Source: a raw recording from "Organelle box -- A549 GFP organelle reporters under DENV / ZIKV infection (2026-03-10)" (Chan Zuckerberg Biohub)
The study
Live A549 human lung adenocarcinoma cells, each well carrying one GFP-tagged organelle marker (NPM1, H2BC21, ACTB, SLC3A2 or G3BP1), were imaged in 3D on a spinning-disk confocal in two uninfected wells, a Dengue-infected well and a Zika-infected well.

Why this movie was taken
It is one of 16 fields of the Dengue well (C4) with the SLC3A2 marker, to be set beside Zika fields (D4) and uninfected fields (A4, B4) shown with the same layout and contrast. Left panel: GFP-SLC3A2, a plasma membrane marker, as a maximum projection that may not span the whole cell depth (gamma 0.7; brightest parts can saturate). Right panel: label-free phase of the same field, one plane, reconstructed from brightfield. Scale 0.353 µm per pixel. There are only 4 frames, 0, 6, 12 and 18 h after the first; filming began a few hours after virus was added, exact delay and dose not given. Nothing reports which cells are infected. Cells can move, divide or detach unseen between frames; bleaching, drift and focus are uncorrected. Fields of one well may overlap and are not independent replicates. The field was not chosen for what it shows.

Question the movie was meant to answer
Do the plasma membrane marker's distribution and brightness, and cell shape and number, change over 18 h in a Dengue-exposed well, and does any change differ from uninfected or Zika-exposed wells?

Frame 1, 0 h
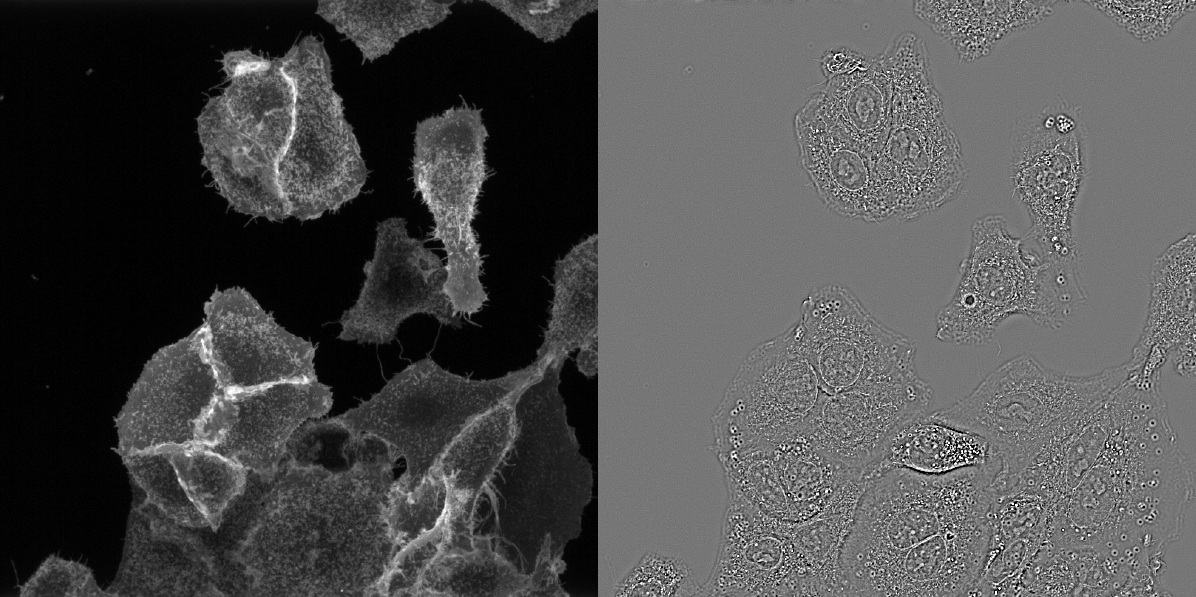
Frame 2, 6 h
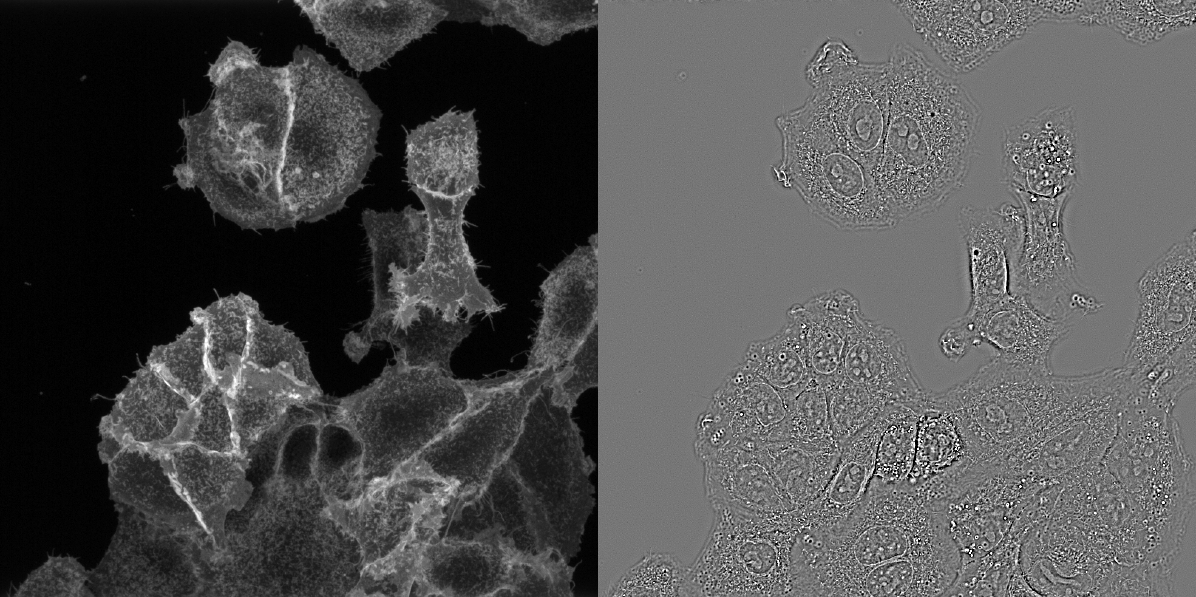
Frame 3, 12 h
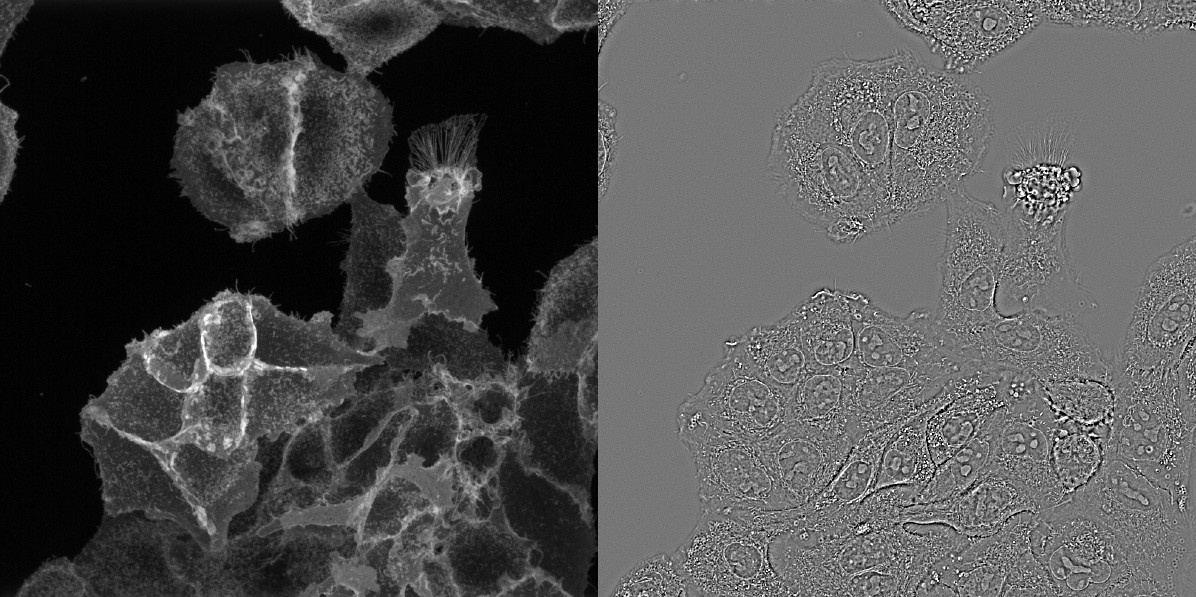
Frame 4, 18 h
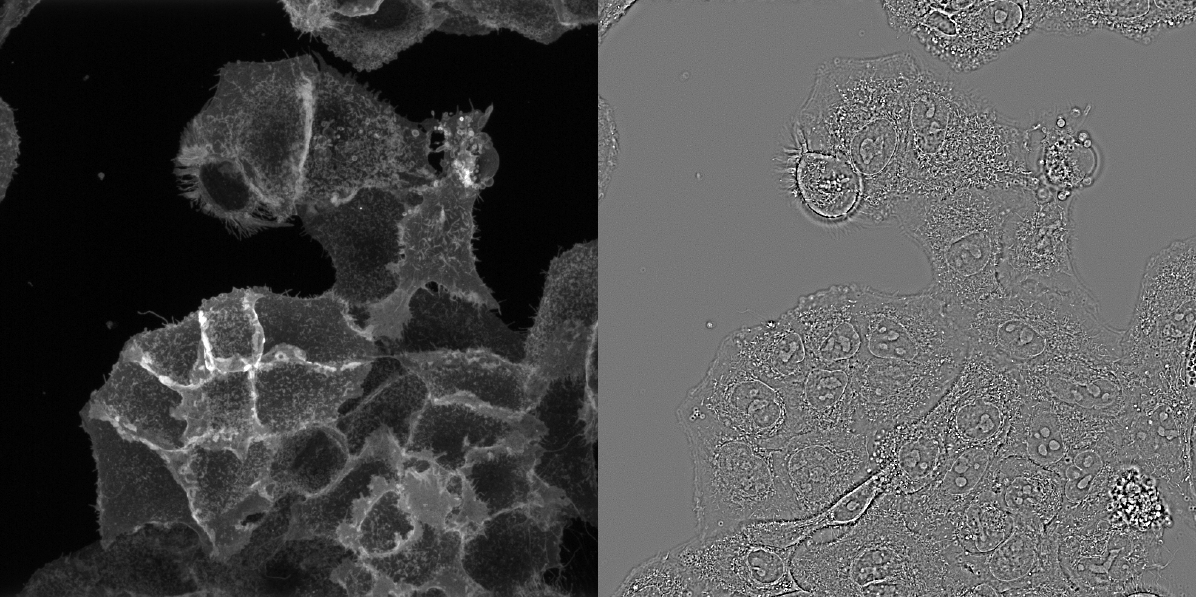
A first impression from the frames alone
The two halves of one elongated cell meet opposite fates. Seen: one elongated body at 0 h, with large vesicles mainly at its upper end, is split by an SLC3A2-bright boundary at 6 h. The upper half is then full of refractile vesicles; it collapses by 12 h and fragments by 18 h. The lower half stays flat, keeps its contact and spreads. Inference: vesicles or damage present before division may have gone mainly to one daughter, leaving the other viable. Alternatives are two overlapping cells at 0 h, or infection or death unrelated to inheritance. Cytokinesis itself was not caught.

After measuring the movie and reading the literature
One cell dies while its attached neighbour survives
In a Dengue-exposed well a long lung cancer cell is seen six hours later as two joined parts; one fills with bubbles and dies while the other stays flat, but this is one event and neither its cause nor any inheritance of damage could be tested.

Tests that could not be run come first. Mitosis was not filmed, only one phase plane is available, and no nuclear, caspase or infection reporter is shown. Sisterhood, inheritance and the role of Dengue are therefore untested, and the finding is one event.

What is seen is clear. One elongated, SLC3A2-bright cell at 0 h has one obvious nucleus in its wide upper part. At 6 h a bright transverse boundary separates two parts. The upper part is vesicle-rich, becomes a shrunken, blebbing mass with retraction fibres at 12 h, and is fragmented at 18 h. The lower part stays flat, attached and ridged.

A maximum projection can hide depth: it could make two overlapping cells look like one at 0 h, and the single phase plane could miss a nucleus. It could not create the progressive collapse of one part, which appears in both channels. Sampling every 6 h removes the step that matters most.

The simplest account is division in the unfilmed gap, then death of one daughter. In an uninfected field a single cell at 0 h also becomes a bright-boundary pair by 6 h. Among six hand-chosen boundary-marked groups followed for 18 h, five of them uninfected, none lost a member. The death is thus not the usual outcome, but six selected groups cannot implicate the virus. No clear repeat was found in five other movies.

Was damage unequally inherited? I first found equal spot density at 0 h, but that did not survive retesting. The upper end is modestly richer at low thresholds and in bright-pixel fraction, and equal with another split line or for larger spots. The upper end also holds the nucleus and thicker cytoplasm. By 6 h the upper part is denser at all five thresholds, but that could be early dying rather than its cause. The data do not decide. The lower part does not keep spreading after 6 h (876, 994, 872 um2).

One further puzzle is that no nucleus is resolved in the survivor at 12 and 18 h, although nearby cells show theirs. A nucleus-free survivor would be interesting, but a possible nucleus in the neck at 6 h, cover by the dying cell and an indecisive classifier keep this unlikely.

The record has no paper. The nearest opened work shows aggresomes passing to one daughter in human cells (PMC1750924). What remains new is a single unfilmed pair, of low interest until the z-stack and predicted-nucleus channel are checked.

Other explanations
1. Two cells overlapping or joined at 0 h, or a neighbour arriving by 6 h: about 20%. For: 6 h gaps; smooth distinct lower foot and a thin bright longitudinal line in the neck at 0 h. Against: no transverse boundary or second nucleus seen at 0 h.
2. Lower part without a nucleus (unequal chromosome segregation or pinched-off cytoplasm): about 10%. For: no nucleus resolved at 12 and 18 h. Against: possible nucleus in the neck at 6 h (0.76), hidden upper edge, single plane, indecisive classifier.
3. Unequal inheritance of pre-existing vesicles or damage decides fate: about 10%, a mechanism that could act within the leading account. For: a modest upper excess at 0 h at low thresholds and in bright-pixel fraction, and a clear excess at 6 h. Against: equal at other splits and for larger spots; the upper end also holds the nucleus and thicker cell body; one event; vesicles unidentified; load at birth not filmed; vesicles may be an early sign of dying.
4. Dengue-driven death: not separable. Infection is unreported; vacuolated or dying cells also appear in other infected fields, but the refractile detector also marks mitotic and thick cells and gives no death rate. The 0 of 6 comparison groups dying are too few and too selected to implicate virus.
5. Display or projection artefact for the basic sequence: under 1%.

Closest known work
Nearest opened: PMC1750924 (passages). Human cell lines with aggresomes divide normally and one daughter inherits the aggregates; cells with many scattered inclusions divide late, giving two abnormal daughters. Same: damage load and daughters. Differs: labelled protein aggregates, filmed mitoses, many cells; here unlabelled vesicles, no filmed mitosis, one event. Left as new: only a single incompletely filmed pair with opposite fates in a Dengue-exposed A549 well.
PMC7500557 (opened, passages): artificially enucleated cytoplasts spread within 3-5 h of reseeding; relevant to rival 2 only.
PMC9640912 (opened, passages): live DENV infection reporter in U2OS; passages returned describe no sister fates.
PMC12322191 (abstract only): C. elegans division with one surviving and one dying daughter and unequal mitochondria; programmed, in vivo.
PMC12341899 (abstract only): enucleated cells migrate; artificial enucleation.
PMC5180086 (abstract only): Zika, mitotic abnormalities and apoptosis in neural progenitors.

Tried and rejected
My own first claim that vesicle density was equal at 0 h: withdrawn, it depends on threshold and split. Ring filter for nuclei: not specific. Random-forest nucleus map: controls overlap background, not decisive. Refractile-area detector across six movies: marks mitotic and thick cells, no death rates claimed. Phase drift registration: failed. DENV_6 and ZIKV_11 candidates: DENV_6 not traceable; the ZIKV_11 vacuolated group gave no clear survivor/dying pair.

